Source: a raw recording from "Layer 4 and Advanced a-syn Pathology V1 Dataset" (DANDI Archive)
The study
Alpha-synuclein preformed fibrils (PFFs), which seed Lewy-like aggregates, were injected into mouse primary visual cortex (V1), and neuronal calcium was imaged there in living mice. Layer 4 was followed at 3-6 months after injection, and Thy1-jRGECO1a mice at an advanced stage, 11-13 months.

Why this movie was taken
It is one of many recordings collected to follow V1 activity; this is a spontaneous activity run from Thy1-jRGECO1a mouse 1160, 12 months after injection. The file does not say whether this mouse got fibrils or was a control. Two-photon imaging; jRGECO1a is a red calcium indicator in excitatory neurons that brightens when they fire. It does not label aggregates. Left: fluorescence, fixed contrast. Right: same field, rise above each pixel's 30th percentile in this clip (dF/F), black 0% to white +30%; fine speckle is noise and embossed edges are tissue motion. The clip covers 59.6 s in 150 frames, about 0.4 s apart, each averaging 4 raw frames taken at 10 per second, with further smoothing in time and space, so brief events are blurred. Frames were rigidly aligned (shift up to 1 px). It is an excerpt (raw frames 2265-2864 of 3000). Scale not recorded; the picture may be rotated or mirrored.

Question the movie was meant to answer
Does fluorescence change in this field during a spontaneous run, and if so where, when and in how many places?

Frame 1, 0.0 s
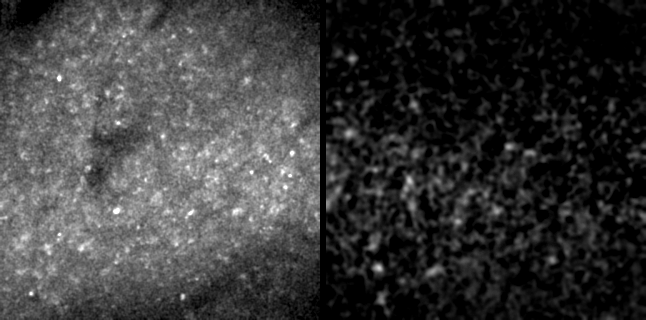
This is living mouse primary visual cortex, where excitatory neurons carry jRGECO1a. When such a neuron fires, calcium enters through voltage-gated channels, binds the indicator and brightens it; pumps and buffers then clear the calcium over hundreds of milliseconds or longer. Without a controlled stimulus, activity comes from recurrent cortical circuits and from thalamic and brain-state inputs. The study asks whether seeded alpha-synuclein pathology alters this activity, but this mouse's treatment is unknown and aggregates are unlabelled, so the clip shows only the activity pattern.

Most of the tissue is a dense felt of labelled processes, probably dendrites and axons, with few clearly outlined somata. A branching dark gap is probably the shadow of a blood vessel. The small, very bright puncta need not be active: many barely stand out in dF/F, and in other work jRGECO1a collects in lysosomes, while ageing neurons build up autofluorescent lipofuscin.

The network is now near its resting level. A few compact spots, mostly in the lower-left tissue, rise modestly above baseline and could be single somata or dendrites with raised calcium. The surrounding neuropil there is also faintly elevated, perhaps weak shared activity or the tail of an earlier event, though one frame cannot separate these from noise.

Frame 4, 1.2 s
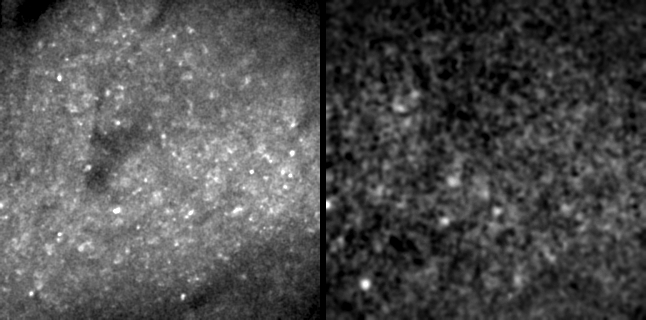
The neuropil brightens by roughly a tenth across most of the field, including upper tissue that was near zero at the start. It builds over about a second, so it is not the fading tail of an earlier event suggested before. Shared synaptic and spiking input reaching many dendrites and axons could cause this, as in cortical state fluctuations. The bright puncta keep their contrast and the vessel gap brightens in step with its surroundings, which argues against a large focus shift. A punctum that appears at the field's very margin is better explained by a slight sideways shift of the tissue.

Against this rise, a few compact spots turn over. The early lower-left spots fade, two on the right brighten by 0.4 s and are largely gone by 1.2 s, and a few central ones plus a new lower-left one are strongest at 0.8-1.2 s. Their staggered timing suits separate neurons or dendrites firing briefly rather than one synchronous burst, though local movement could still contribute to the weakest.

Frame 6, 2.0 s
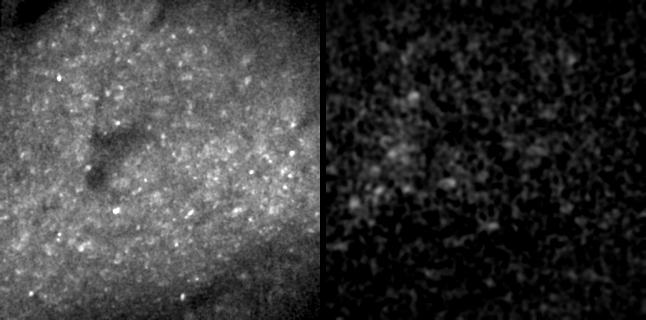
The shared neuropil signal collapses. It eases slightly by 1.6 s, then drops sharply across the field by 2.0 s, leaving the lower and right tissue close to baseline. As calcium, this would mean that shared input has ended and pumps are clearing the dendrites and axons. So steep a fall is possible for this indicator, whose signal halves in about 0.1-0.2 s after visual responses in anaesthetised Thy1-jRGECO1a mice (PMC6181368). The bright puncta neither dim nor blur as the neuropil falls, so a focus shift is unlikely to explain most of it.

Local signals do not follow one time course. The bright lower-left spot is mostly gone by 1.6 s, too fast to suggest sustained firing, while a spot above the vessel gap persists, dimming. In the centre, one spot fades as a near neighbour peaks at 1.6 s; others nearby hold position, arguing against sideways drift. By 2.0 s, a loose patch of tissue beside and below the gap is modestly raised, possibly local activity in a few processes or somata, or uneven tissue movement.

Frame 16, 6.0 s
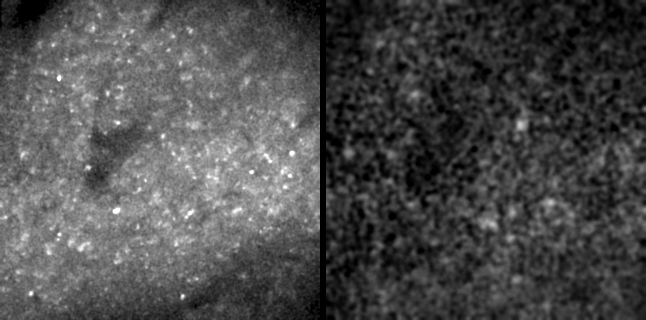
The network swings from a trough to a broad rise. Neuropil signal falls below baseline almost everywhere at 4.0-4.4 s, begins to lift in the upper tissue by 4.8 s, partly returns by 5.2 s, mainly in the upper and right tissue, then climbs across most of the field by 6.0 s, most strongly in the lower and right tissue. Shared input withdrawing and returning, as in cortical state changes, is a reasonable cause: total fluorescence falls about 8% below its usual level, yet the bright puncta keep their brightness. Axial movement or blood overlying the tissue should have dimmed or blurred them as well. The vessel gap does look slightly broader by 6.0 s as its surroundings lag, so a small vascular or tissue change may be superimposed.

Local signals suggest separate sources. One upper-right spot is bright at 2.8 s and mostly gone by 3.2 s, when a small group right of centre appears; its brightest member peaks at 3.6 s and has nearly vanished by 4.0 s. These are probably brief calcium transients in different neurons or dendrites. By 6.0 s a different set stands out, right of the gap and in the lower-right tissue. The streak near the upper-left dark edge at 5.2 s is probably motion.

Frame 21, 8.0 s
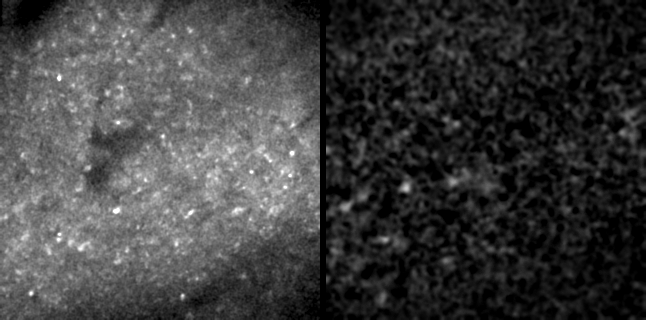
The network moves from broad, weak elevation into a scatter of local events, then quiets. The shared neuropil signal holds through 6.4 s while the spot right of the vessel gap fades. A new set then peaks around 6.8 s: two compact spots in the upper-left tissue and several smaller ones left of and below the gap. Most weaken by 7.2 s, but the brightest, above and left of the gap, stays strong until then and is nearly gone by 8.0 s.

These are the clearest candidates so far for spiking neurons. At the brightest, a rounded body fills in around a smaller spot that is visible at rest, as a soma filling with calcium would, while neighbouring puncta hold position; a focus change is therefore unlikely. Their near coincidence suggests shared drive, and different decays suggest separate sources. A curved spot below the gap could be a soma's cytoplasm.

Neuropil eases through 7.6-8.0 s but stays a few percent above baseline, and a diffuse patch right of the gap lingers, probably locally active processes. A new spot appears at the gap's lower edge. Bright puncta dim slightly at 8.0 s, so small tissue movement could contribute there.

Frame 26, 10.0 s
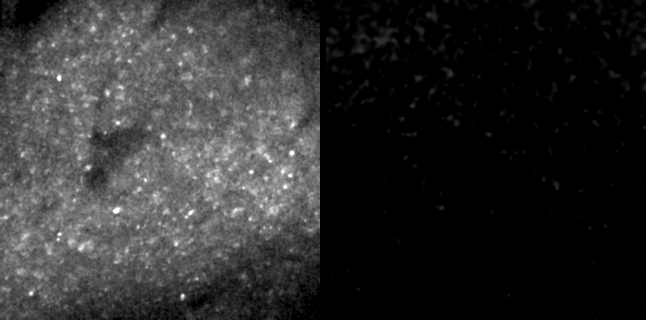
The network's local activity dies away, and then the whole field sinks below its usual level. The spots at the gap's lower edge and in the left tissue fade from 8.0 s, while the patch right of the gap shrinks to one compact spot at 8.4 s and is gone by 9.2 s. Others start later: one in the lower tissue peaks at 8.4 s, and two in the upper tissue peak at 8.8 s and are weak by 9.2 s. These staggered, roughly one-second rises and falls would suit separate neurons or dendrites firing briefly and then clearing calcium.

Neuropil falls first around and left of the gap, then in the lower right, with the lower-left and upper tissue lasting longest. The puncta recover from their slight dimming by 9.2 s and stay at full brightness as total fluorescence falls a further 5% by 10.0 s, and the gap darkens only in proportion to the tissue around it. Axial movement or blood absorption should have affected the puncta too, so waning shared input to dendrites and axons is the better explanation. That need not mean silence: elsewhere in V1, neuropil signals rise and fall together over at least 200 µm, far more coherently than single cells (PMC5519560).

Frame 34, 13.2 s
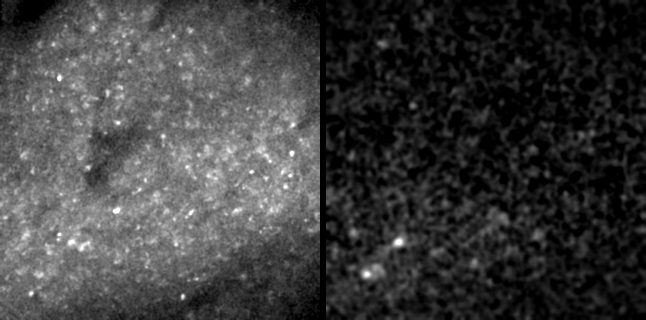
Two neighbouring neurons in the lower-left tissue become active one after the other, while the rest of the field recovers from its trough. The first is faint at 11.2 s, strong by 11.6 s, brightest around 12.0 s and still raised at 13.2 s. A signal lasting about two seconds greatly outlasts the indicator's half-decay of 0.1-0.2 s measured in Thy1-jRGECO1a mice under light anaesthesia (PMC6181368), so repeated spiking probably keeps calcium entering. The second appears by 12.8 s and is stronger at 13.2 s, as a fainter patch lights up beside the first. Both also brighten in raw fluorescence while nearby puncta hold position, so calcium is a better explanation than tissue shift. Shared local input, or two parts of one cell, could explain their closeness; the staggered onsets favour separate sources.

The neuropil stays low at 10.4 s, then climbs back unevenly, ending highest in the lower tissue. The vessel gap narrows and softens somewhat meanwhile, but the bright puncta keep their contrast, so movement out of the focal plane is probably a minor part of the recovery.

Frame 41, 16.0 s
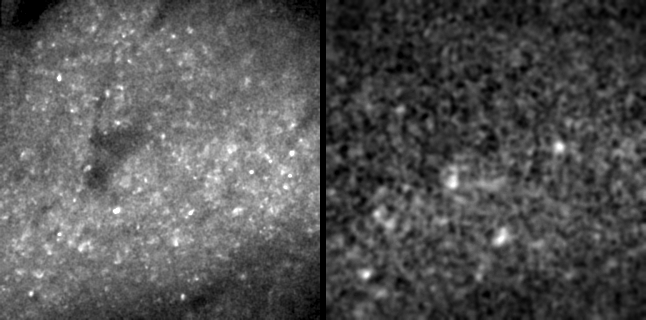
The network passes through another dip and then returns with a different set of active sites. The older lower-left neuron stays strong until 14.0 s and nearly vanishes by 14.4 s, so its activity lasted about three seconds, while its later neighbour fades from 13.2 s. An upper-left source, the same one that fired at 6.8 s, is bright at 13.6-14.0 s and faint by 14.4 s, suggesting a second short burst from one cell. A right-hand source is faintly active at the same time.

Neuropil sinks almost everywhere at 14.4 s. By 15.2 s the upper tissue recovers while the lower tissue stays dark, and by 16.0 s the lower tissue is the more elevated. The bright puncta do not dim where the neuropil is low, so shared input returning at different times to different territories fits better than tissue tilting through focus.

The right-hand source lights again and more strongly at 15.6 s, ahead of the others. By 16.0 s sources beside the vessel gap and in the lower tissue have strengthened, with fainter ones to the left. Several also brighten in raw fluorescence, so they are probably calcium transients. The older lower-left site brightens again too, suggesting the same cell has reactivated. The streak beside the gap could be a dendrite or motion.

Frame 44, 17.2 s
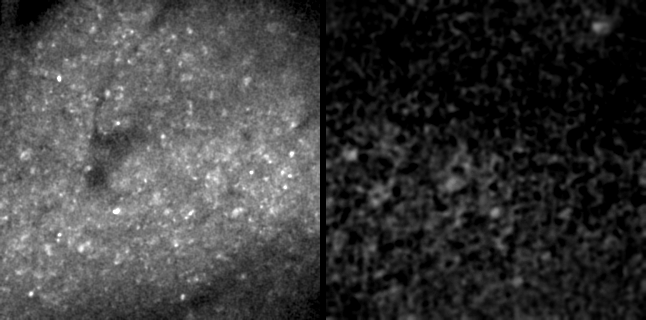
The active set from 16.0 s switches off at different rates, and the network settles back toward baseline. The right-hand source is gone by 16.4 s, while the neuron beside the vessel gap peaks then and stays raised through 16.8 s. The reactivated lower-left site and the lower-tissue source last until 16.4 s and are largely gone by 16.8 s. A close neighbour above the lower-tissue source becomes clear as that source fades, and outlasts it. This handover suggests separate neurons or dendrites with different burst lengths. The streak beside the gap has faded by 16.4 s, leaving its origin unresolved.

Neuropil subsides first in the upper tissue by 16.8 s and is back at baseline there by 17.2 s, while the lower tissue is still about 5% raised. This is a return from a high level rather than a new trough. The puncta and the contrast of the gap barely change, so waning shared input is the simplest reading. Against this decline, an upper-right patch strengthens from 16.8 to 17.2 s, and a compact left-hand site emerges by 17.2 s: possibly newly active cells.

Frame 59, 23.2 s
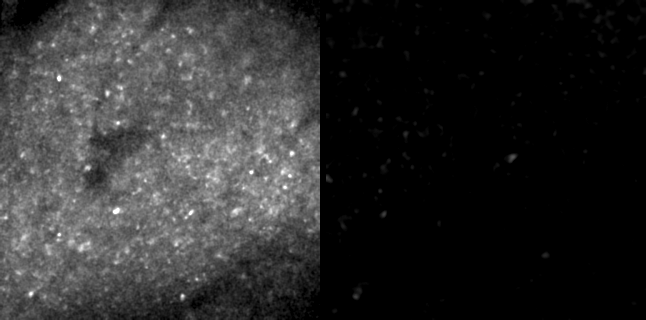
One neuron above and left of the vessel gap fires two strong bursts about three seconds apart while the surrounding network waxes and wanes. Its site is faint at 18.4 s, is the brightest in the field at 19.2 s and is gone by 20.0 s. It flares again at 21.6-22.0 s, almost as strongly, and dims by 22.4 s as a spot just beside it peaks. It is the site that was brightest at 6.8 s, so this cell is repeatedly active. A rounded body fills in each time while neighbouring puncta hold position, so calcium entry is a better explanation than focus shift. Between its bursts a left-hand site, already weakly active around 17.6 s, lights at 20.4-20.8 s. A lower-tissue source is clear at 18.4-18.8 s, weakens, then faintly returns at 21.2 s. The upper-right patch from 17.2 s is gone by 18.4 s.

Neuropil recovers by 18.4 s, falls first in the lower tissue at 19.2 s and then broadly, partly recovers, and drops about 7% below its usual level by 23.2 s. The bright puncta dim by only a few percent around 22.4 s and are recovering at 23.2 s, so movement may add a little, but a withdrawal of shared input probably explains most of the fall. The few remaining specks are weak evidence of activity.

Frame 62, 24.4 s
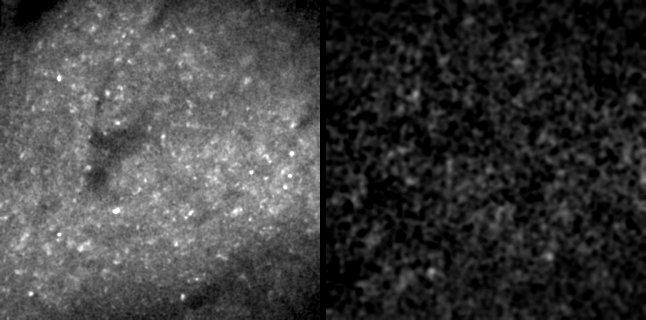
One neuron or dendrite in the lower-right tissue, near the edge of the dark margin, becomes active while the surrounding neuropil is still in its trough. One of the specks I called weak evidence at 23.2 s was therefore probably the start of a real transient: it strengthens at 23.6 s, peaks near 24.0 s and dims by 24.4 s. Its steady position and its rise ahead of the neighbouring tissue favour local calcium entry from a short burst, although a local focus change is still possible. The brighter speck right of centre is gone by 23.6 s, so it adds little.

The neuropil then recovers over about 0.8 s, first in the upper and right tissue at 24.0 s and across the field by 24.4 s. Returning shared input is the likely cause, since the bright puncta hardly change while the tissue around them brightens by 7-8%. The vessel gap's thin upper branch becomes a little clearer at the same time, so a small movement of the tissue may accompany it. Faint patches in the lower-left and upper-left tissue barely exceed this background.

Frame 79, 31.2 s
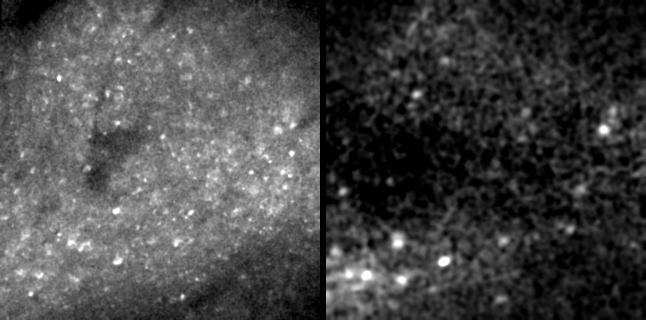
Several neurons in the lower-left tissue become active together by 31.2 s, in the strongest group event so far. At least five compact sites stand out, with raised neuropil around the lowest ones, while tissue around the vessel gap stays dark. Two are the neighbouring pair that fired at 12-13 s. Shared local excitation, with spiking cells and surrounding processes filling with calcium, would fit this. The brightest site was moderately raised at 30.0 s, so its activity began before the full group lit. It fills in as a rounded body with a short process, like a soma and proximal dendrite, and a right-hand source also brightens in raw fluorescence, favouring calcium.

Earlier, a curved chain below and left of the gap is active at 25.2-25.6 s and gone by 26.8 s; it includes the curved spot from 6.8 s and the site at the gap's lower edge from 8.0 s. Another cell right of centre in the lower tissue peaks alone at 26.4 s. The chain's uppermost site reactivates at 29.6-30.0 s, when an upper-tissue source flares strongly, gone by 31.2 s. Between these events, at 28.0-28.4 s, the central neuropil sinks while the upper-left and lowest tissue stays raised. Uniform silencing would not produce this banding; regionally different input could, and steady puncta give no sign of tilt.

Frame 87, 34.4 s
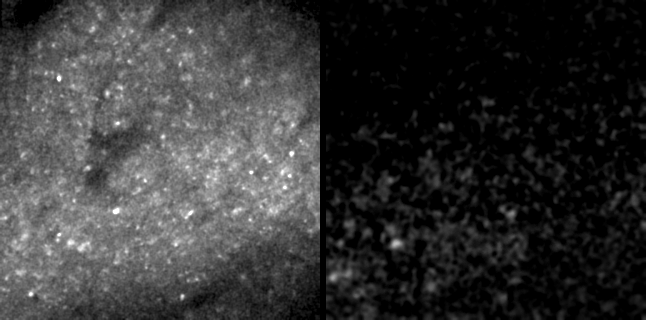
The lower-left group of neurons winds down one member at a time, so the shared drive I proposed at 31.2 s probably ends in separate bursts. The lowest-left site is stronger at 31.6 s, as one in the left tissue and one above the vessel gap also brighten. By 32.4 s the brightest site of 31.2 s is gone and a close neighbour below and to its left is active, lasting until about 33.2 s. Other sites keep their positions, so this handover suggests a second cell rather than whole-field drift; that neighbour had also glowed briefly at 24.4-25.2 s. A source in the lower tissue peaks near 32.0 s, and the compact right-hand source is gone by 32.4 s, leaving a diffuse patch beside it.

One original member dims by 33.2 s, then flares again at 34.0 s and weakens by 34.4 s: probably a second burst from the same cell. It does so as neuropil sinks, first in the upper tissue. The bright puncta are about 5% dimmer from 32.8 to 34.0 s, so slight tissue movement accompanies the start of this decline, but they recover by 34.4 s while the neuropil keeps falling, which leaves waning input as the main candidate.

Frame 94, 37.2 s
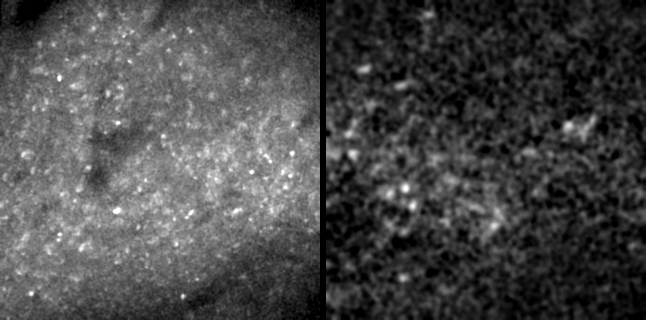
The network comes out of its trough into a new round of local activity, with sites joining in sequence. An upper-right neuron is barely visible at 36.0 s, intense at 36.4-36.8 s and much dimmer by 37.2 s, suggesting a brief, strong burst; the same site flickered at 0.4 s. As it fades, a patch just beside it lights up, possibly a neighbour or another process of the same cell. A left-margin source follows a similar course, and a compact site just below it strengthens as it weakens. By 37.2 s, three tightly grouped sites below and left of the vessel gap, two in the upper-left tissue and a branching patch below and right of the gap are also active. Two of the three grouped sites belong to the chain that fired at 25.2 s, so this ensemble has returned. Some left-hand sites brighten in raw fluorescence while stable puncta hold position, favouring calcium entry, probably with shared drive.

Before this, the trough moves from the upper tissue to the lower right by 35.2 s, then lifts. Puncta in the dark lower tissue stay as bright as before, so the sweep suits shared input leaving different territories at different times better than tissue tilting through focus. The site that flared at 34.0 s lingers faintly until 35.2 s.

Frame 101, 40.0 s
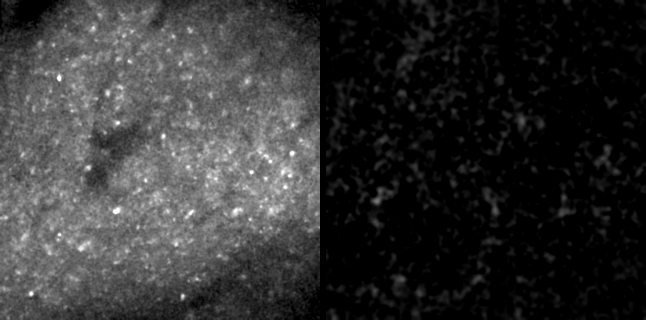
The round of local activity peaks and then ends site by site, before a field-wide trough. The three grouped neurons or dendrites below and left of the vessel gap start to fade at different times: one is weaker by 37.6 s, while its lower neighbour is brightest then. Two sites near the left margin rise and fall together, peaking near 38.0 s and gone by 39.2 s, which suggests shared drive or two parts of one cell. The lower one also loses its raw brightness by 40.0 s as steady puncta remain, favouring calcium clearance over drift. The patch beside the upper-right source sharpens into an elongated shape at 37.6 s, perhaps a dendrite, and is faint by 38.4 s.

The branching patch below and right of the gap reduces to one compact site, active from about 37.6 to 39.6 s. Its dimmer branches fade earlier, so it may be a separate source or a slower-clearing part of the same cell.

By 40.0 s neuropil drops abruptly everywhere. The gap looks broader, but its contrast with nearby tissue is nearly unchanged and the bright puncta do not dim, so the sudden withdrawal of shared input is a better explanation than axial movement or blood volume.

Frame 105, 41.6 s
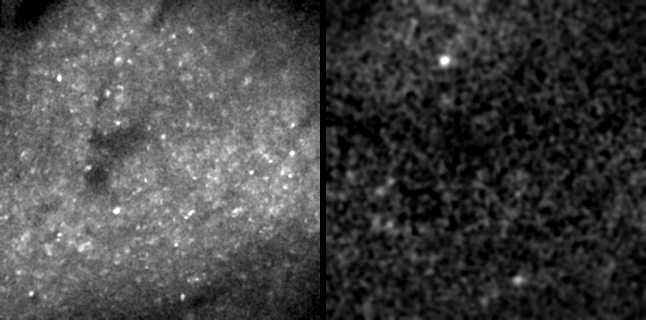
One neuron in the upper tissue, above the vessel gap, starts a strong burst as the network leaves its trough. Its site is indistinguishable from background at 40.8 s, bright by 41.2 s and brighter still at 41.6 s. This suggests calcium entering faster than it is cleared, probably during repeated spiking. What lights up is a rounded body about twice the width of the fixed punctum it surrounds, while that punctum and its neighbour stay where they were. This is what a soma filling with calcium would look like, and a structure drifting into focus is much less likely.

The neuropil reaches its lowest level at 40.4 s, barely lifts at 40.8 s, then returns across most of the field by 41.2 s, while tissue around the gap lags. The puncta keep their brightness throughout, so returning shared input is the likely cause. A faint pair below and left of the gap emerges during this recovery, and a lower-tissue source appears by 41.6 s. Those staggered onsets suggest separate sources.

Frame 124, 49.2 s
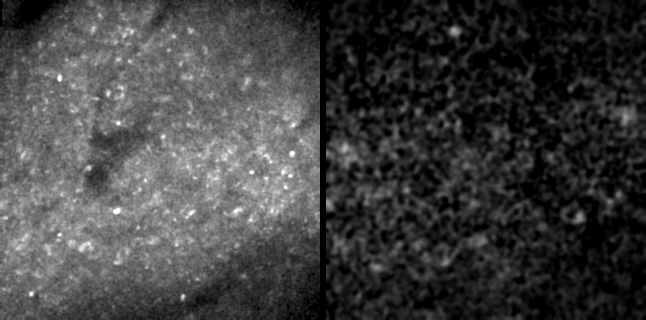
The neuron above the vessel gap fires again in a second, stronger burst. Its signal has nearly vanished by 42.8 s, so the first burst was short; the same site lights at 46.4 s, peaks at 46.8 s and is almost gone by 47.6 s. The same rounded body fills in while adjacent puncta stay fixed, so calcium is a better explanation than a repeated tilt, even though the central tissue is dark both times. Three fainter upper-tissue sites join the second flare amid raised neuropil, which would suit shared local drive; a streak along the upper-left dark edge is more likely motion.

The lower-tissue source is at its strongest at 42.0-42.4 s, just after the first flare, and returns at 46.0-46.4 s, just before the second. The lower-left cell that took over at 32.4 s fires beside it at 46.4 s. Between flares, a compact source beside the gap's lower lobe is clear only at 42.8 s. A lower-left cluster brightens then, leaving different single sites at 44.0 and 45.6 s, probably separate cells or processes.

Neuropil dips to about baseline at 48.0 s, most on the right, then partly recovers by 49.2 s. A faint curved source in the lower-right tissue could be a soma's cytoplasm around its nucleus.

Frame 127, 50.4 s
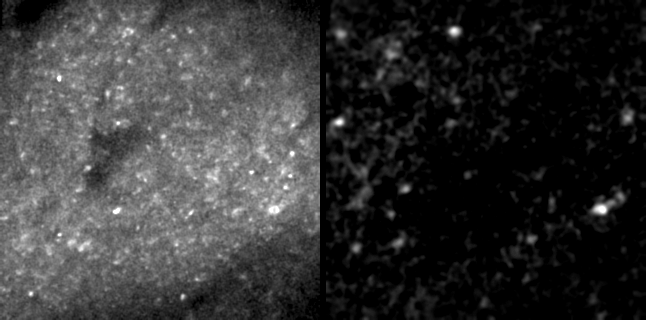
A small part of the network becomes strongly active while the surrounding neuropil sinks. In the lower-right tissue, a neuron to the right of the curved source brightens sharply by 50.0 s and is stronger at 50.4 s, with a dimmer patch attached, perhaps a process or neighbour. The curved source fades as this happens, so the new site is probably a separate cell or process, which leaves the soma reading of the curve unresolved. The new site gains raw fluorescence while nearby puncta hold position, favouring calcium entry during a burst.

An upper-tissue source, the one that flared at 30.0 s, climbs steadily from 49.2 s, and a left-margin one turns on abruptly by 50.0 s. The right-hand source is already dimming by 50.4 s, as is an upper-left patch that peaked at 50.0 s. These mixed time courses suggest separate bursts.

Neuropil falls first in the centre and right by 50.0 s, then more widely, lasting longest on the left. Bright puncta are about 6% dimmer throughout this interval, so the tissue has probably moved slightly, but they were already dim while the neuropil was still high. Movement therefore does not account for the timing of the fall, and waning input remains the likelier main cause.

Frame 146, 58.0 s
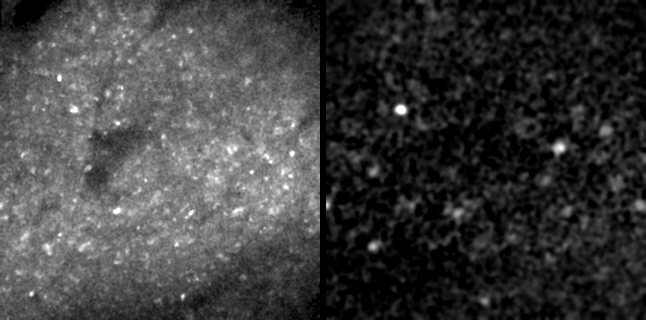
The network loses its active set, drops into its deepest trough, then restarts with sites used before. The lower-right neuron is dark by 51.6 s, so its strong burst was brief. By then another upper-tissue site and several small ones right of the vessel gap are raised, including the upper-right neuron of 36.8 s. At 52.8 s almost the whole field is below baseline, with total fluorescence about 10% under its usual level, while the bright puncta keep their full brightness. Axial movement, blood absorption or a loss of detected light would have dimmed the puncta as well, so the diffuse signal of the neuropil itself has fallen, probably because shared input to many dendrites and axons pauses.

Neuropil returns diffusely by 54.4 s, mainly in the lower tissue, then sinks again. One lower-left site, a member of the 31.2 s group, is active at 54.4 s, undetectable at 55.6 s and stronger at 56.8 s, probably two bursts from one cell.

By 58.0 s that site is gone. The cell above and left of the gap that fired at 6.8, 19.2 and 22.0 s is now brightest, with the right-hand source of 15.6 s active again and a weaker one at lower left; all three gain raw fluorescence among steady puncta, favouring calcium entry. A faint ring right of centre could be a soma's cytoplasm, but is near noise.

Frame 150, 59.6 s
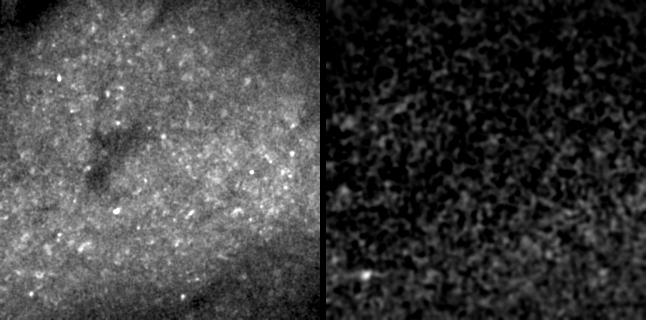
The active neurons from 58.0 s wind down at different rates, as calcium is probably cleared after separate bursts. The right-hand source dims by 58.4 s and is gone by 58.8 s, while a near neighbour briefly shows. The lower-left source leaves only a trace by 58.8 s. The site above and left of the vessel gap dims sharply by 58.4 s but lingers faintly until 59.2 s. Steady puncta persist in raw fluorescence, supporting local clearance over drift. The possible soma ring fades too, so it stays unproven.

Neuropil lifts slightly by 59.2 s, then sinks in the upper tissue at 59.6 s while the lower tissue stays weakly raised. The lowest-left neuron, the one that fired at 12.0, 16.4 and 31.6 s, flares again in the last frame, also in raw fluorescence, on a thin horizontal streak barely visible at 59.2 s. Its return to a site with several earlier transients favours another burst from the same cell, but texture changes in this noisier last frame, and the clip ends before any decay could separate calcium from motion.

